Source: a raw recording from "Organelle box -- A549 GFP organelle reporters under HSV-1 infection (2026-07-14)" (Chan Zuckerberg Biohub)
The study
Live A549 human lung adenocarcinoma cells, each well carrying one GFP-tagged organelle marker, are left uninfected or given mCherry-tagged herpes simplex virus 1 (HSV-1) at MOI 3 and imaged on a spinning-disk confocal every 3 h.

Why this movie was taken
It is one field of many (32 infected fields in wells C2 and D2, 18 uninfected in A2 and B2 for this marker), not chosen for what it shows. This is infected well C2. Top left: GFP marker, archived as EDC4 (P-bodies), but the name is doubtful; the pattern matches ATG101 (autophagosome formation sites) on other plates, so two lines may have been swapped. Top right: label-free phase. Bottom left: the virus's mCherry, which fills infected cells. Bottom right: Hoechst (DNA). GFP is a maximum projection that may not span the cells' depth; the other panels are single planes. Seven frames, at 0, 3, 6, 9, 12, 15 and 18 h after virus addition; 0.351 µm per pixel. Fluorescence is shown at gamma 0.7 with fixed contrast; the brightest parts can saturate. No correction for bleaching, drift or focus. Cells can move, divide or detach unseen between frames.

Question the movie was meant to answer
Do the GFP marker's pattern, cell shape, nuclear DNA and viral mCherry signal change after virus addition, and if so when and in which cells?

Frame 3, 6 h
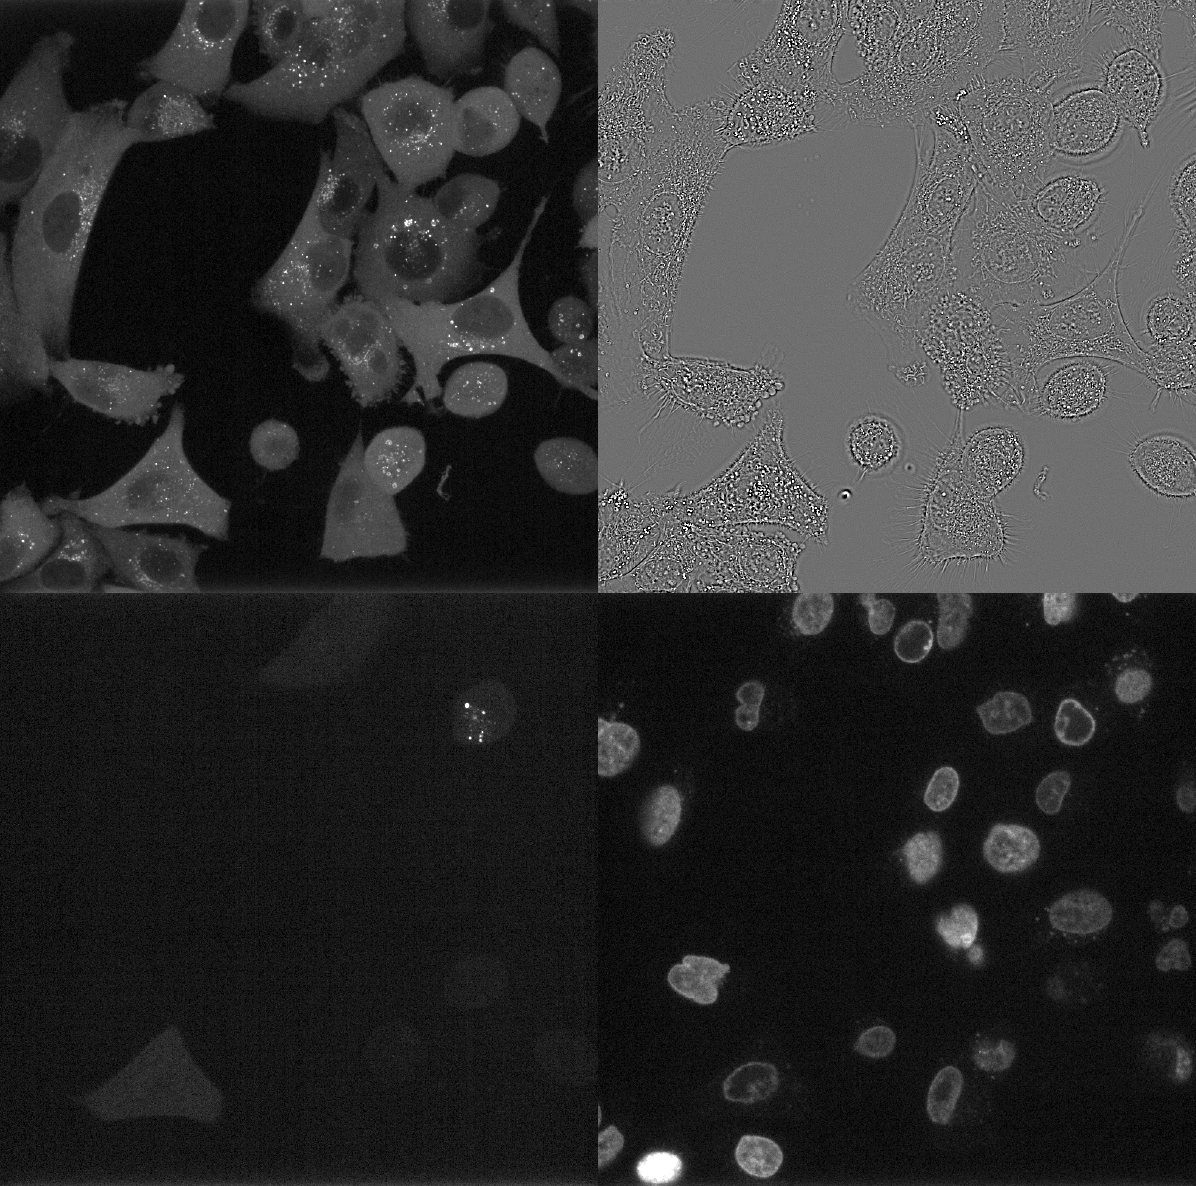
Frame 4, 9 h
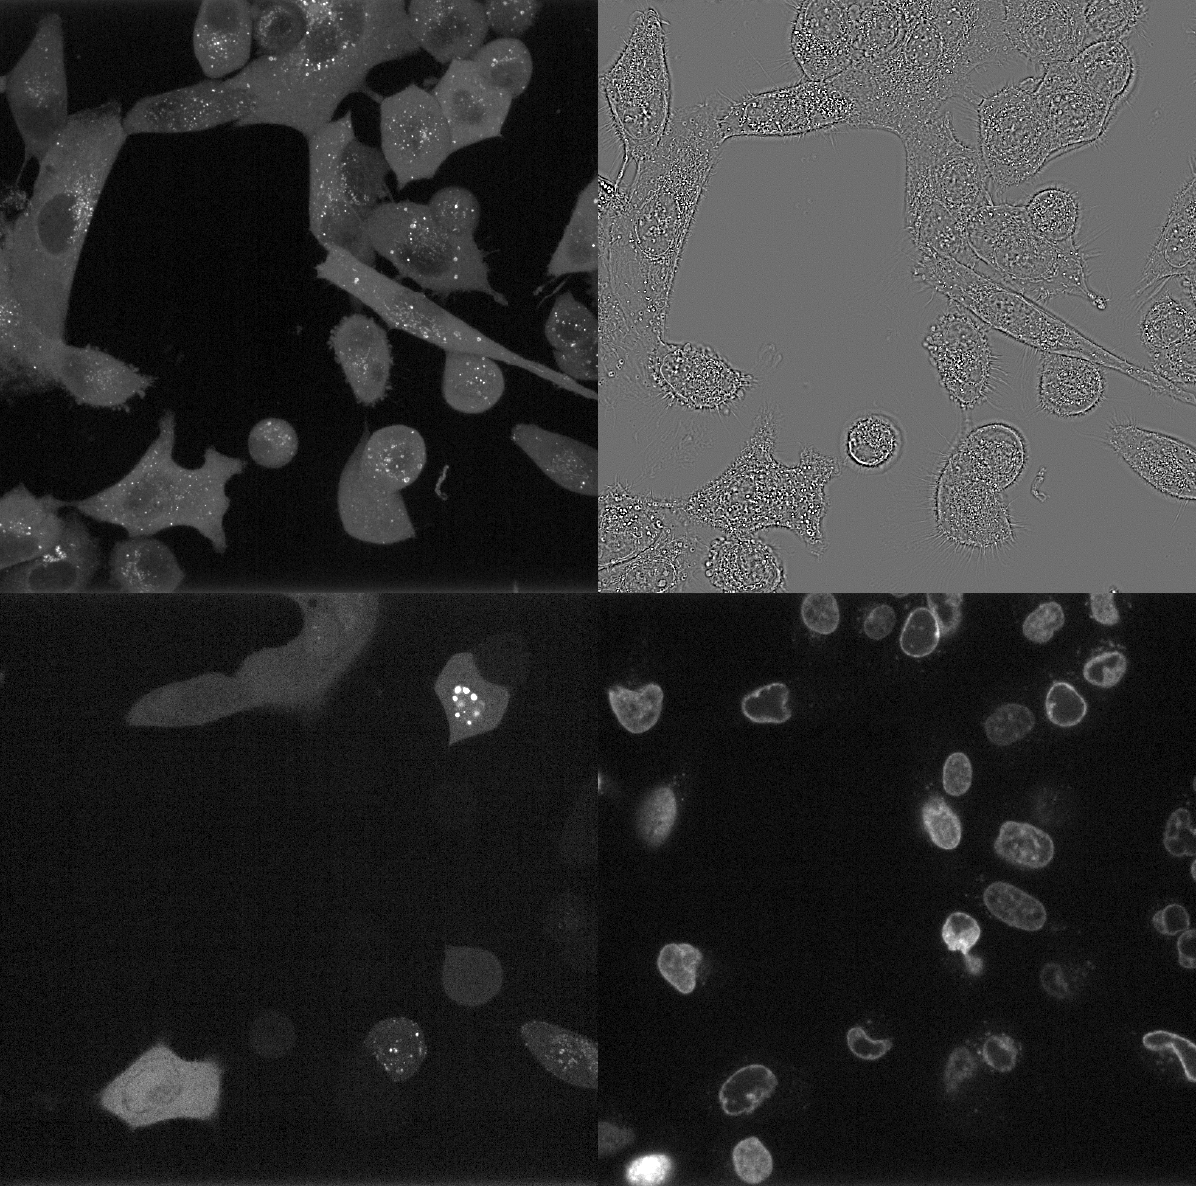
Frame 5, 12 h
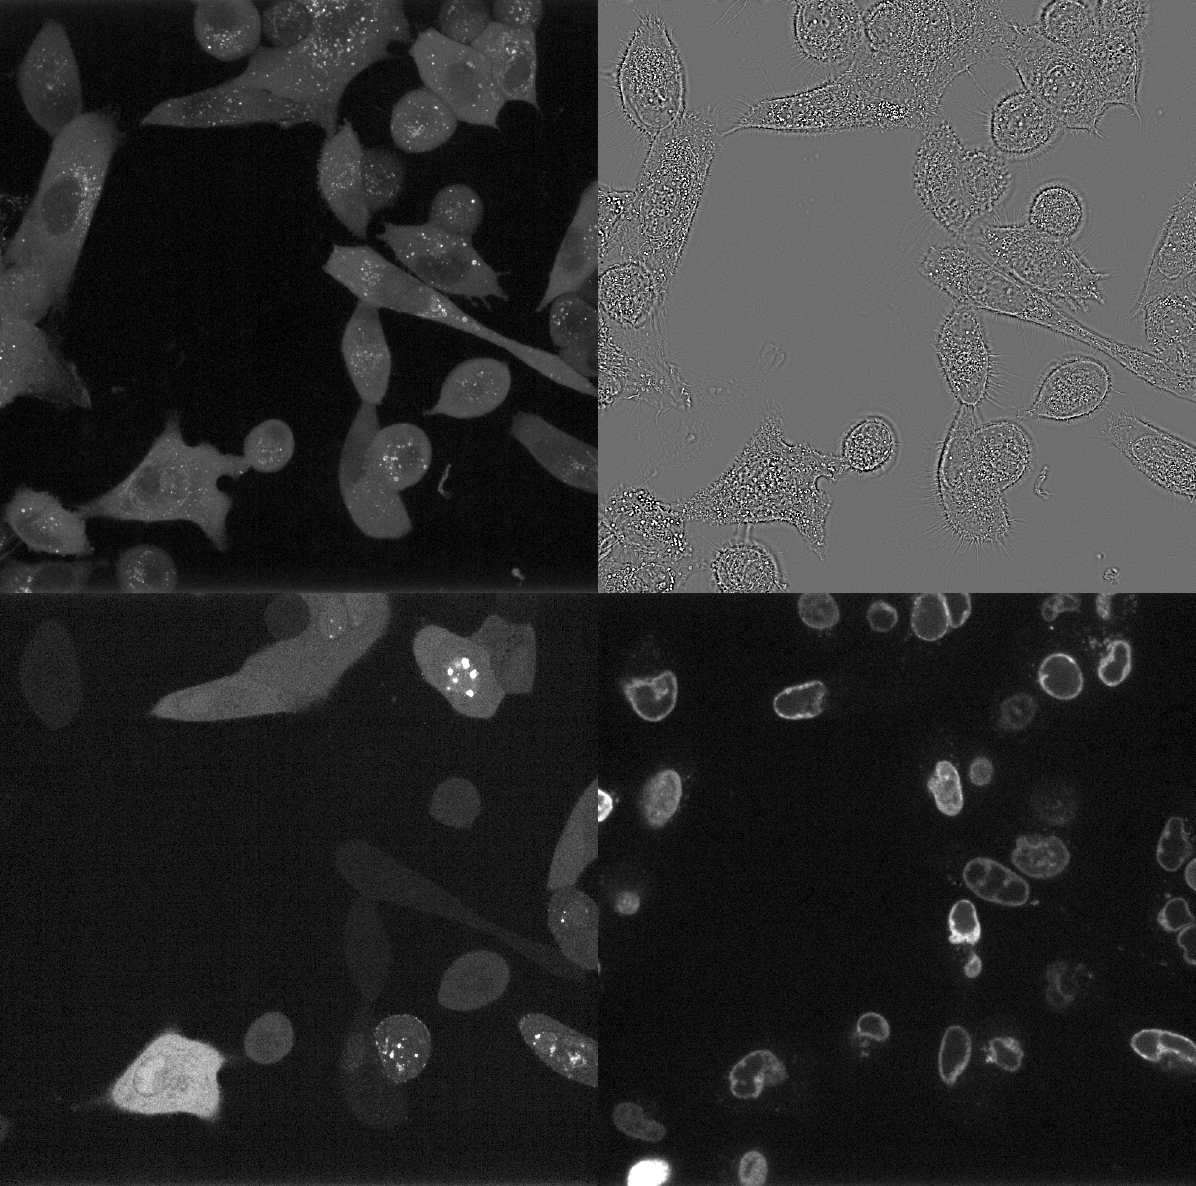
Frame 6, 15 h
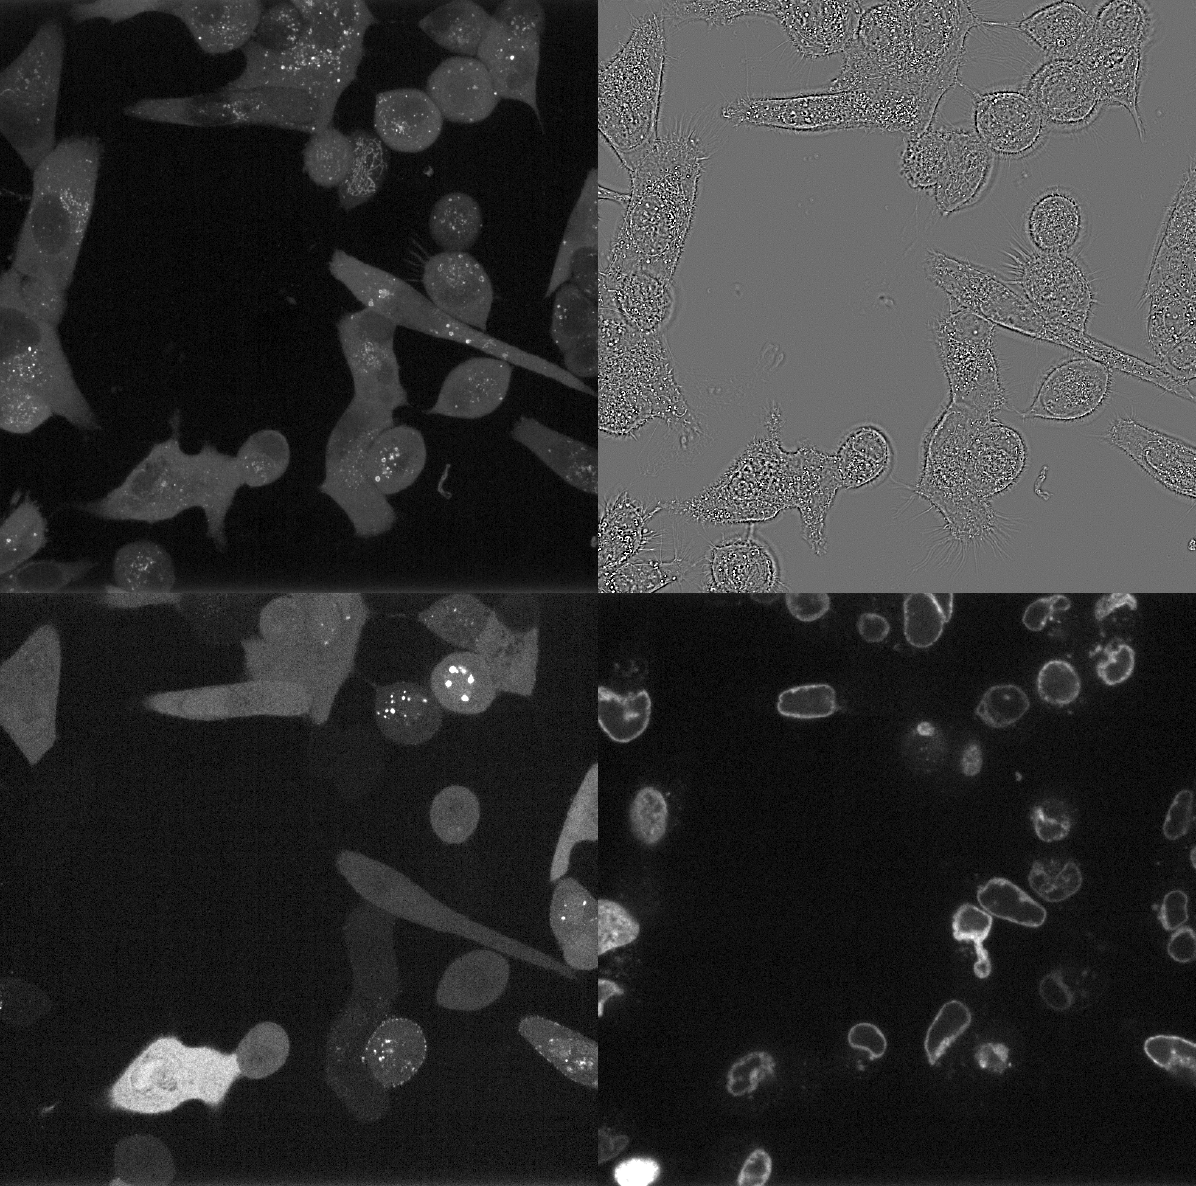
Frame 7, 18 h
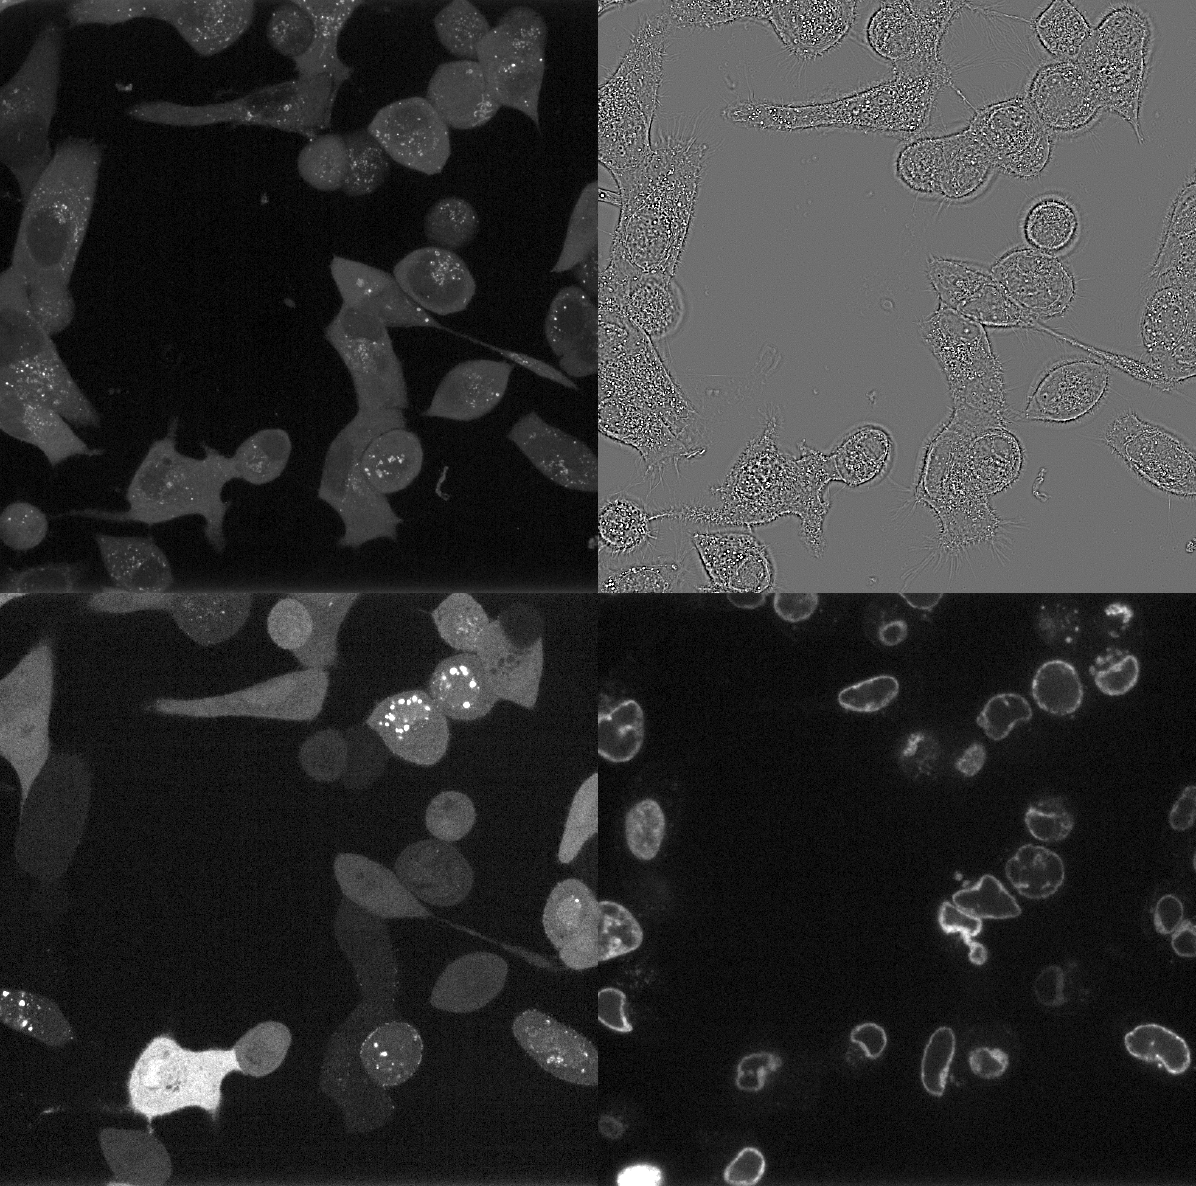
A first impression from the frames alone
Two lasting viral mCherry states: nuclear puncta at modest brightness, or very bright but diffuse. The frames show some cells forming bright mCherry puncta at or within 3 h of reporter onset, mostly inside the cleared nucleus. The triangular cell becomes by far the brightest and stays essentially diffuse through 18 h, and the large flat cell gains only a few small puncta late. Puncta therefore do not simply follow total reporter. In other work, some fluorescent tags on the capsid protein VP26 make nuclear aggregates, but the tag here is not stated. Inference: the states could be different stages of the viral cascade (late-gene-competent or stalled), different host states, or a mixed virus stock in which some genomes express a fusion and others mostly free mCherry.

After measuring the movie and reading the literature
Viral red nuclear clumps do not follow brightness
In four fields of cells infected with red-tagged herpes virus, 19 of 87 cells had three or more red clumps, mostly in the nucleus, and 58 had none that could be detected; how red a cell was overall did not predict which, and the clumps look like known aggregates of tagged virus-shell protein.

Herpes simplex virus copies its DNA in the nucleus, pushes host chromatin to the rim and builds capsids in the cleared space. In this movie the virus's red protein appears by 6 h and is arranged differently from cell to cell. The first reader saw two lasting states: nuclear puncta at modest brightness, or very bright and diffuse.

What counts against that comes first. Among 87 cells in four infected fields, 19 had three or more dots and 58 none, and brightness did not predict which (rho -0.05). The result holds in the cells where pasted real dots are reliably recovered. Dot totals run continuously, so two separate states are not shown. Persistence is partial: 24 of 30 dot-free tracks stayed dot-free and six gained dots, and six of ten tracks starting with dots still had three or more at the end. By 18 h the triangular cell is so close to the display ceiling that no dot could be seen.

The contrast between the named cells is nonetheless real. The once-rounded cell has bright dots at 6 h, when its diffuse signal is barely above background, and keeps them. The triangular cell becomes far brighter without large ones, and pasted dots show they would have been seen at 9 h and, for the larger sizes, at 12 h. Dots favour the nucleus (145 of 159, against about 104 by area). Two uninfected fields are dark. All three other infected movies contain both kinds of cell.

A sister field holds a cell with a granular nucleus and cytoplasmic specks. With the dots, this resembles the grainy and aggregate nuclei of HSV-1 carrying a fluorescent VP26 capsid protein (PMC3432071). I infer a tagged structural protein, but the tag is not named and nothing here tests it.

Why most cells show no dots is untested. Stalled early infection is not a general answer: chromatin rims exceeded my cut-off in 20 of 43 dot-free nuclei and 6 of 15 dotted ones, although more than half of the dot-free nuclei fell below it. One virus with variable expression or assembly is the simplest account. A mixed stock is possible: dotted cells hold somewhat more of their diffuse red in the nucleus (p=0.001), but the ranges overlap and out-of-focus dots could cause it. Clustering of dotted cells, which would have helped, lost significance once overlapping discs were removed (p=0.097).

A single plane, shrinking and saturation could hide dots, especially small ones in bright cells: only 10 of 20 bright dot-free cells would have revealed a medium one. What is left as new is modest: live A549 cells in which, over four fields, red brightness does not report whether these nuclear clumps are present. Deciding the cause needs the construct, isolates filmed side by side, capsid staining and an mCherry z-stack.

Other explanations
1. Mixed or recombining stock, some genomes giving the aggregating fusion and others mostly soluble red (about 0.3). For: puncta-free cells have nucleus/cytoplasm near 1 (28 of 30 measurable between 0.90 and 1.23), while cells with 3 or more puncta, spots masked, run 0.97-1.59 (n=15, p=0.001); mixed plaques are known for VP26-fusion virus. Against: the two ranges overlap heavily (7 of 15 punctate cells at or below 1.20), out-of-focus aggregates could raise the nuclear value, and neighbour clustering, nominally significant at first (6 pairs against 2.5, p=0.036), fell to 5 against 2.5, p=0.097 (p=0.083 at the lower threshold) once overlapping discs were removed. No sequence or plaque test possible here.
2. Free mCherry plus misfolded-protein foci (VICE) (about 0.15). For: a misfolded GFP model protein enters them (PMC2752995). Against: does not readily explain the granular nucleus or edge specks. No chaperone stain.
3. Puncta simply follow total mCherry (below 0.05): rho -0.05, n=87.
4. Saturation, detection limit or single plane (as the full account about 0.1). Sensitivity tested: 55, 54 and 48 of 58 puncta-free cells would have shown spots of 694, 393 and 237 units; among those brighter than 300, 17, 16 and only 10 of 20. So small puncta in bright cells are often missed. Out-of-plane puncta cannot be tested: mCherry is a single plane.
5. GFP bleed-through or autofluorescence (below 0.02).

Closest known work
Nearest: PMC3432071 (opened; passages, not all). HSV-1 with tagged VP26: 'single', 'grainy' and 'aggregate' nuclei in one culture; aggregates in 25% of nuclei at 6 h and 70% at 10 h with GFP-VP26. Same: form, timing, nuclear site, mixture. Differs: known tag, Vero/HeLa/RPE, mostly fixed. Left as new: live A549 cells, and no brightness-puncta relation in 87 cells, which I did not find plotted there.
PMC4664988 (opened): review; calls these aggregates dead-end; fluorescent VP26 pseudorabies recombinants, including an mCherry one, gave mixed plaques. Differs: plaque size, pseudorabies.
PMC2752995 (opened): VICE foci. PMC7948757 (opened): two-colour stage reporter; mixed stages at one time; gC-mCherry is membrane-bound. PMC6570482 (opened): single-cell heterogeneity and abortive cells. PMC12153267 (opened): late-protein threshold. PMC5138200 (opened): mCherry recombinants, genomes expressed per cell.

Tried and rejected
Automatic segmentation over-split cells, so discs were placed by hand; track choice was also by hand. A co-localisation script failed on panel width and was rerun. Nucleus/cytoplasm ratios from a check were contaminated by neighbours and were replaced by masked, non-overlapping measurement; my earlier statement that most strongly aggregated nuclei were 1.4-1.9 was too strong. Chromatin scores of a check (9 of 19 punctate and 21 of 49 puncta-free above 1.1) reused nuclei shared by discs; replaced by unique nuclei. Neighbour clustering dropped. Not possible here: z-stack, capsid or late-protein stain, polymerase inhibitor, plaque sequencing, and the other 28 infected fields.
Data form: panels are shrunk, 8-bit, gamma-coded, with saturation; mCherry is one plane. These can hide puncta (small, out-of-plane, or in the brightest cells) and so can inflate the puncta-free class and blur any brightness relation. They are unlikely to create the discrete bright spots, absent from uninfected fields. GFP projection does not affect the mCherry panel.

